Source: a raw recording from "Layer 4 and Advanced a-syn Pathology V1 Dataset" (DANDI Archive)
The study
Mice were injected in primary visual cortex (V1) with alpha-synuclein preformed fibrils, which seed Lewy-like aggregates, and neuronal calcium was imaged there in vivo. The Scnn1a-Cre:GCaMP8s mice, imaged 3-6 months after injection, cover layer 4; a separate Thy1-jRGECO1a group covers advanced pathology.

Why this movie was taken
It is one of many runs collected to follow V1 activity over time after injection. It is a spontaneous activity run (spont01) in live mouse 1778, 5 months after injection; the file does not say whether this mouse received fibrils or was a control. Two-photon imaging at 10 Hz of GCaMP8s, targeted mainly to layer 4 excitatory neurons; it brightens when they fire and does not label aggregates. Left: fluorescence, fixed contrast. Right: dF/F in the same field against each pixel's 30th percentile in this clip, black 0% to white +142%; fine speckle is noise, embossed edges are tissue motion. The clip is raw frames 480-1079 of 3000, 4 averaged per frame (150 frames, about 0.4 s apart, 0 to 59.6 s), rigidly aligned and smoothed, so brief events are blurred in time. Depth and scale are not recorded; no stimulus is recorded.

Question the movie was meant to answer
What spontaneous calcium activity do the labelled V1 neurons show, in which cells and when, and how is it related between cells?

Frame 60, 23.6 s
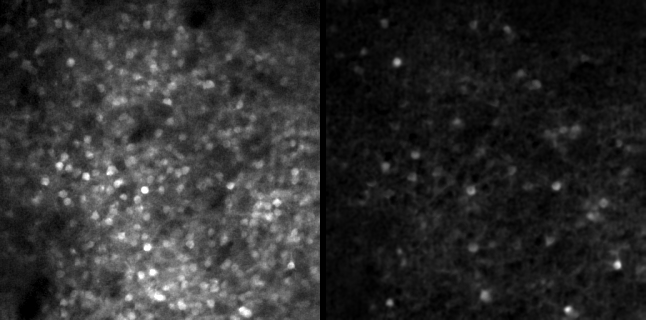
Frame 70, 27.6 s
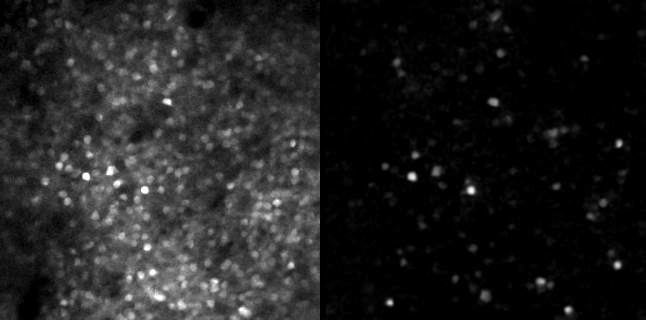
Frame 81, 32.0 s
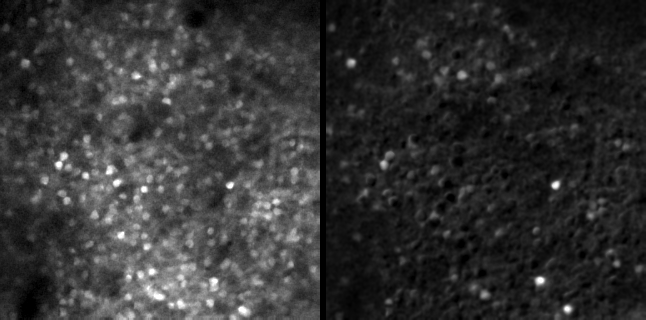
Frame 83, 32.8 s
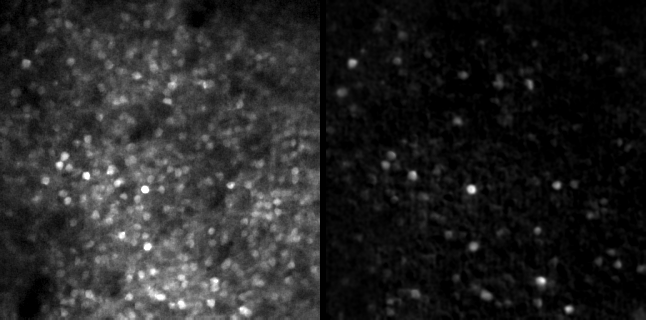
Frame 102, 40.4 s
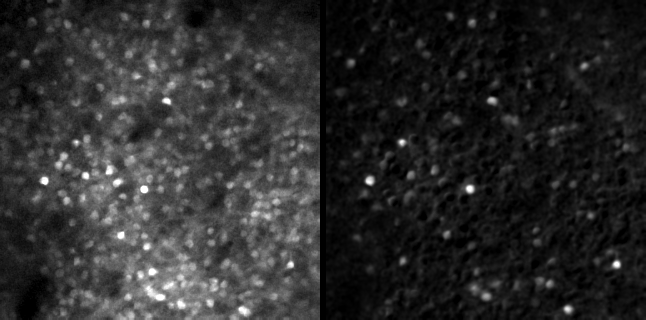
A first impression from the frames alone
The same three separated neurons appear to be re-recruited in two bursts, suggesting a repeating partial ensemble. Seen: at 24-28.8 s the left-of-centre and central neurons are very bright and a cell below the centre is weakly raised. At 32.8-34.0 s cells at the same three places are among the strongest in the field. At 40.4 s the central one returns very strongly and the left one only weakly. This qualifies the summary's view that partners simply change: a core may recur with variable gain. Inference: recurrent excitation or common input to a fixed subset could do this; a long raised-excitability epoch in each cell would look similar.

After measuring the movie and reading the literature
Three neurons brighten together during one active spell
In one minute of a mouse's spontaneous visual-cortex activity, three separated nerve cells stayed active for about 20 seconds and rose together twice, but once we allow for their having been picked out of 252 active cells, and for the long active spell, this does not show a special repeating group.

Three neurons in a dense V1 field do rise together: all three at frames 60 and 82-83, and two of three at frame 100. Crops show the same cell bodies throughout, with under half a pixel of residual shift. Two details differ from the first reading. The lower cell is already clearly recruited at frame 60. And the central and left cells do not return to baseline between rises; all three ride on one epoch of about 20 s. Relative burst size cannot be judged for the central cell, which is clipped throughout.

The claim of a repeating ensemble needs three tests. The first is timing beyond slow co-elevation. Taken alone, the triplet passes: shifts of up to 1.2 s lower its high-passed correlation, and none of 4,000 surrogates matched it, before or after motion correction. Shuffles preserving each cell's onset count and the population count leave a whole-clip pair excess (6-10 against 1.1-2.5); within the epoch, triple coincidences depend on bin placement.

The second is correction for choosing these cells out of 252 active ones. The triplet fails: each of 200 jittered data sets contained some triplet at least as tightly coupled, and 337 real triplets are too. The criterion is harsh, since the reader picked bright rather than correlated cells, but no claim for this trio survives it.

The third is membership overlap between the two events. With the trio removed, 8, 3 or 2 cells step in both, depending on threshold, against 3.4, 1.9 and 0.65 expected; only the loosest threshold is significant. Among the 55 other cells raised in the epoch, overlap is at chance. Long raised activity therefore accounts for much of the apparent re-recruitment, as the first reader warned. That pool was defined partly from the same frames, so a small true overlap could be hidden.

The field as a whole does hold more coupled triplets than jitter allows (157 against a maximum of 29), as does one of four other movies; three do not. Coordinated spontaneous activity is real here, but this trio is not singled out.

Motion is a poor account of the main rises: they last seconds and survive regression, and a control bright cell stays uncorrelated in the epoch. Averaging four raw frames hides lead and lag but cannot create rises in separate somata. The excerpt, a fifth of the recording, is what limits the evidence to two or three events.

Mechanism is untested. Running, arousal and screen content were not recorded, and the cells could not be found in the same mouse's other runs. Spontaneous V1 ensembles, stable and transient, are already described in layer 2/3 (PMC8376248). The mouse's fibril status is unknown, so nothing here bears on disease.

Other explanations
1. A real repeating ensemble (recurrent wiring or dedicated common input) to which the three belong: not excluded. For: nominal timing tests, field-wide excess of coupled groups. Against: no selection-corrected support, other members overlap at chance given the epoch, two full events. About 20%.
2. Global arousal, movement or unseen visual change: population onset counts alone do not explain the pair coincidences, but selective shared drive is open as behaviour and screen are unrecorded. About 10% as the main cause; it may also supply the shared drive above.
3. Tissue motion, z-shift, brightness: neuropil rises accompany some onsets and seed maps are dominated by motion texture. Against: rises last seconds, are soma-shaped, survive regression, and a control bright cell has r about 0 with all three in the epoch. About 5% for the main rises. The C-L fast correlation outside the epoch (0.66) may be partly motion.
4. Different somata: excluded in plane.
5. Processing: 4-frame averaging and smoothing blur onsets to about 0.4 s, so lead/lag is lost and near-coincident onsets can look simultaneous, but they cannot create rises in separate somata. Clipping flattens peaks. The 60 s excerpt (600 of 3000 raw frames) limits the count to 2-3 events and can make one epoch look exceptional.

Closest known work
Nearest: PMC8376248 (opened in passages): awake mouse V1 layer 2/3; spontaneous ensembles detected against circular-shift surrogates, some stable for weeks, others transient. Same: co-active subsets in spontaneous V1 activity. Differs: layer 2/3, GCaMP6, many sessions; here one minute, layer 4-targeted line, unknown treatment. Nothing established is left as new.
PMC9197391 (opened in passages): V1 slices; coactivation raises intrinsic excitability and correlated spontaneous activity. Relevant to the raised-epoch account; induced, in slices, layer 2/3.
PMC8643497 (opened in passages): fibril-seeded mice, S1 layer 2/3; pairwise correlation raised during whisking, not stationary. Cannot be compared: this mouse's group is unknown.
PMC11015011, PMC4338011: search openings only.

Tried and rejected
My first reading, a larger group with overlapping membership, was weakened by the selection and overlap tests. The high-passed triplet counts without motion correction are replaced by a check. Gain comparison rejected for clipping. Following the cells into the same mouse's other runs failed. Pixel seed maps show motion texture and were used only for a control-cell correlation. Not possible: the 3000-frame test, behaviour or stimulus regression.

